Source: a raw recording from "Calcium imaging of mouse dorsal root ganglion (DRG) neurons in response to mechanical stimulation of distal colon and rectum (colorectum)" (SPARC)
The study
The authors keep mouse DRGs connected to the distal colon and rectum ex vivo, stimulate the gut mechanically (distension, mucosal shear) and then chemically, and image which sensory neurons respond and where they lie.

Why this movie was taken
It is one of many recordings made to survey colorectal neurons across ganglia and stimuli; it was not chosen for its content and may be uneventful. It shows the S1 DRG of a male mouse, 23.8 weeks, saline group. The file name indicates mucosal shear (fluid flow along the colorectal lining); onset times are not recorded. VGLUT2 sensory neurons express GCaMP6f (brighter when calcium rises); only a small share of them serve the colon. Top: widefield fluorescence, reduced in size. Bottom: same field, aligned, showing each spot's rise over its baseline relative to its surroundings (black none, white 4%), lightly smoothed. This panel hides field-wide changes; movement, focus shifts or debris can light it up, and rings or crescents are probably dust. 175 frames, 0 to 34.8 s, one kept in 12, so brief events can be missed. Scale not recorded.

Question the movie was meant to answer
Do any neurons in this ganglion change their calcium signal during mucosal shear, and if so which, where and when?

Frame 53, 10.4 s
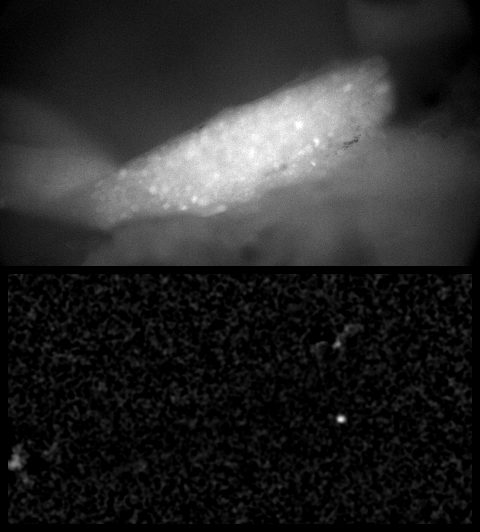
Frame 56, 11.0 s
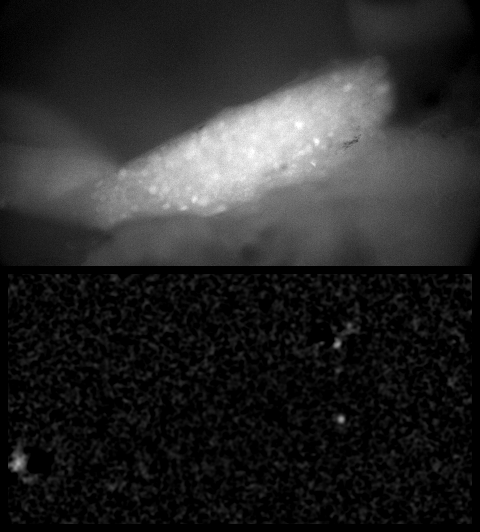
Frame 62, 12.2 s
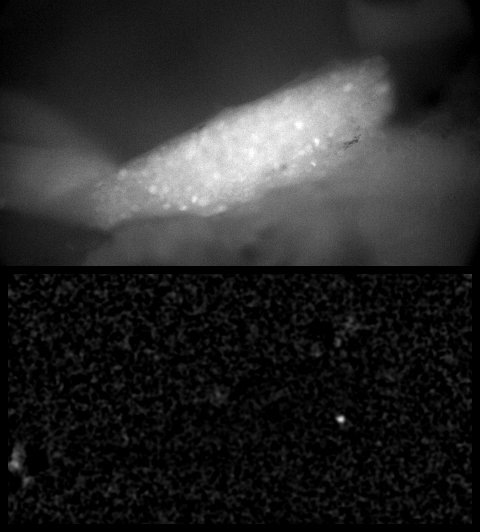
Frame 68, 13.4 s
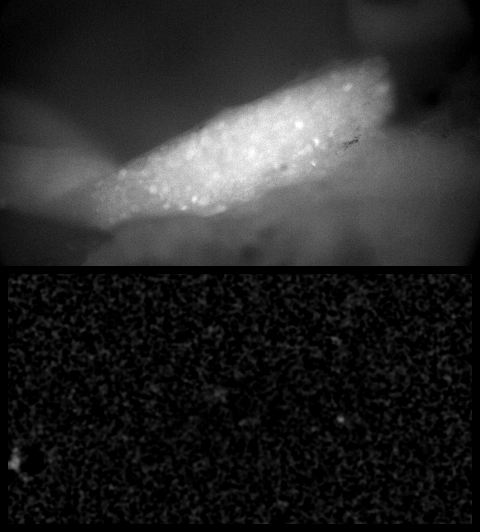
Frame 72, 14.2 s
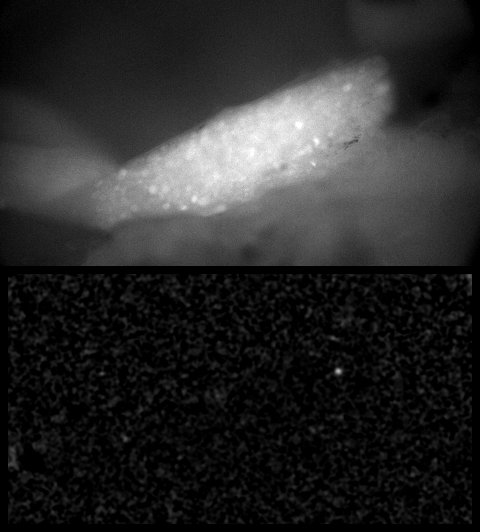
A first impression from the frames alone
One neuron, silent for 9 s, fires a run of bursts starting about a second after the ganglion is pulled. Seen: a compact, soma-sized spot is absent until 9.0 s. It climbs in steps to about 6% at 10.4 s, then peaks again near 12.0, 15.2 and 16.2 s, each time in the same place and with a fade of about a second. It is near baseline by 18 s and rises briefly at 26.4 s. Known: summed GCaMP6f rises with a slow decay fit repeated spikes in one soma. Inference: the onset just after the pull makes this the best candidate for an evoked response. The later bursts, the end around 17-18 s while the ganglion is still largely displaced, and no rise at release suggest an adapting or fluctuating drive rather than a steady one. One trial without a logged onset cannot exclude spontaneous bursting; the notes also report small pre-pull rises in this cell in another shear recording.

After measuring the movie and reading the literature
Sacral gut neuron answers both flow and stretch
One nerve cell in a mouse sacral ganglion gives a short run of calcium bursts soon after fluid apparently starts flowing through the attached bowel, does so more weakly in a second flow recording, and responds much more strongly to the later steps of two recordings in which the bowel is probably being stretched.

No flow or pressure signal was logged and only two shear trials exist, so what drives this cell is inferred. That it is active is seen.

One compact soma at the ganglion's flank is quiet for 9 s, then shows steep rises to 5-7.5% with decays of 1.1-1.4 s, peaking at 10.4, 12.0, 15.2 and 16.2 s, and is near baseline by 19 s. This is what a few spikes or short bursts look like with GCaMP6f. Movement cannot make it: imposing the whole measured displacement changes the trace by about 1%, 6 of 6 sham sites including debris stay at or below 1.1%, and the signal is present without alignment. Keeping one frame in 12 cannot create it, though it can hide brief spikes. The cell is not alone: three other sites flicker, one before the pull.

Is it evoked? The ganglion shifts at 7.8 s and returns at 29.5 s; shifts of nearly the same length in the second shear movie and in another mouse suggest timed flow. In the repeat the same soma rises 1.6-2.2 s after the pull (1.2 s in the main movie) and stops by 12.2 s, but more weakly. A joint circular-shift test gives p = 0.009-0.017, with windows chosen after seeing the data. Against it, single-trial values run from 0.05 to 0.19, an upstroke count gives p = 0.15, and the repeat has no upstroke that passes the same rule. The larger support is distension: background light alone reveals four steps of about 5 s, and this soma rises by 23 and 37% at the last two in one recording and by 16 and 14% in the other. One of those recordings also shows rises of about 4% after the last step, so some ongoing activity is possible. I put evoked at 78%.

Touch on the lining cannot be separated from wall stretch that comes with flow. Flow is driven from pressure columns, and the cell prefers distension. "Adapting drive" fits both shear trials, but adaptation and a fading stimulus remain equal. Early distension steps give 6-7% in one series and at most 1.5% in the other, so the formal class is met in 1 of 2.

The source paper describes this response type in general, not this cell. The nearest paper, from the same group, states that neurons responding to both flow and stretch were absent from S1. Nerve recordings make them about a quarter of mechanosensitive pelvic afferents, with somata in L6-S1. What is left as new is one S1 cell in one mouse: a modest possible exception. A logged flow signal, repeats, and flow without back-pressure would decide it.

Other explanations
1. Distension-sensitive afferent answering stretch or pressure that comes with flow, with no true mucosal sensitivity: about 39%, inside the evoked reading. For: responds far more to distension; ganglion pulled about as far in shear as in distension; flow is driven from pressure columns (PMC7991386 Methods). Against: peaks come 2-8 s after the pull; not decisive.
2. True muscular-mucosal afferent (flow and stretch both effective): about 39%, inside the evoked reading. For: weak separate transients in shear, summed rises in distension, as PMC7991386 describes for the two stimuli. Against: the class requires all four steps; met in 1 of 2 distension recordings.
3. Spontaneous bursting that fell after the pull by chance: about 17%. For: upstroke test p = 0.15, single-trial p up to 0.19, rises after the last step in Lyr0_2, and another cell (338,104) fires before the pull in 2 of 2 shear movies. Against: joint shift test, similar latencies, no event before the stimulus in 4 of 4, strong rises at distension steps.
4. Activation by mechanical pull on nerve or root: about 4%. For: onset follows displacement. Against: no response at release in 2 of 2; activity stops with the ganglion displaced.
5. Movement, focus or debris artefact: under 1%.
6. Lyr0 and Lyr1 being one trial on two cameras, so no true repeat: about 3% (separate from the shares above). Traces do not match at the 2.4 s lag that aligns the pulls; residual motion correlates 0.05 there.

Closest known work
Nearest: PMC6513768 (opened). Same group, mouse line, stimuli and S1 ganglion; Fig 3C caption gives a typical shear response. 791 neurons, 8.3% in S1; states that muscular-mucosal afferents were absent in S1. Same: single-soma transients to shear or distension, fading in 1-2 s. Left as new: one S1 soma active in both kinds of recording.
PMC7991386 (opened): larger survey; defines muscular-mucosal cells; shear spikes mostly below 2 Hz. Pooled by pathway.
PMC6288476 (review, opened): muscular/mucosal afferents are about 25% of mechanosensitive pelvic afferents in mouse, with pelvic somata in L6-S1, so such a cell in S1 is expected.
PMC3791392 (seen in search only): stretch-activated firing at spinal afferent endings in mouse colon; not opened.

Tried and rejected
- Plain cross-correlation alignment, jumpy in the distension movies; replaced by gradient-based local tracking, same cell trace in the main movie. Tracking still jumps in the distension movies, so their displacement is not used for timing (a check failed on a missing option).
- Displacement, debris or alignment residual as cause: rejected.
- Data preparation as cause: the signal was measured on the fluorescence panel, not the processed panel, and is there without alignment. Keeping 1 frame in 12 cannot create it but can hide brief spikes, pre-stimulus ones included, and blurs latency to 0.2 s; spike counts are not possible. Ring subtraction leaves a slow drift of about -2% in Lyr0_3, removed for the joint test.
- Lyr0 and Lyr1 as one trial: not supported.
- Response at release in this cell: none in 2 of 2 shear movies.
- A fixed responding group: (338,122), (310,123), (204,156) and (229,163) respond in Lyr0_3 but 0 of 4 pass 2% in the main movie; different focus may be why. Only (229,163) starts at the pull itself, in Lyr0_3.
- The 9% rise at (314,164) begins before the pull, creeps monotonically and sits on a bright speck; not treated as neuronal.

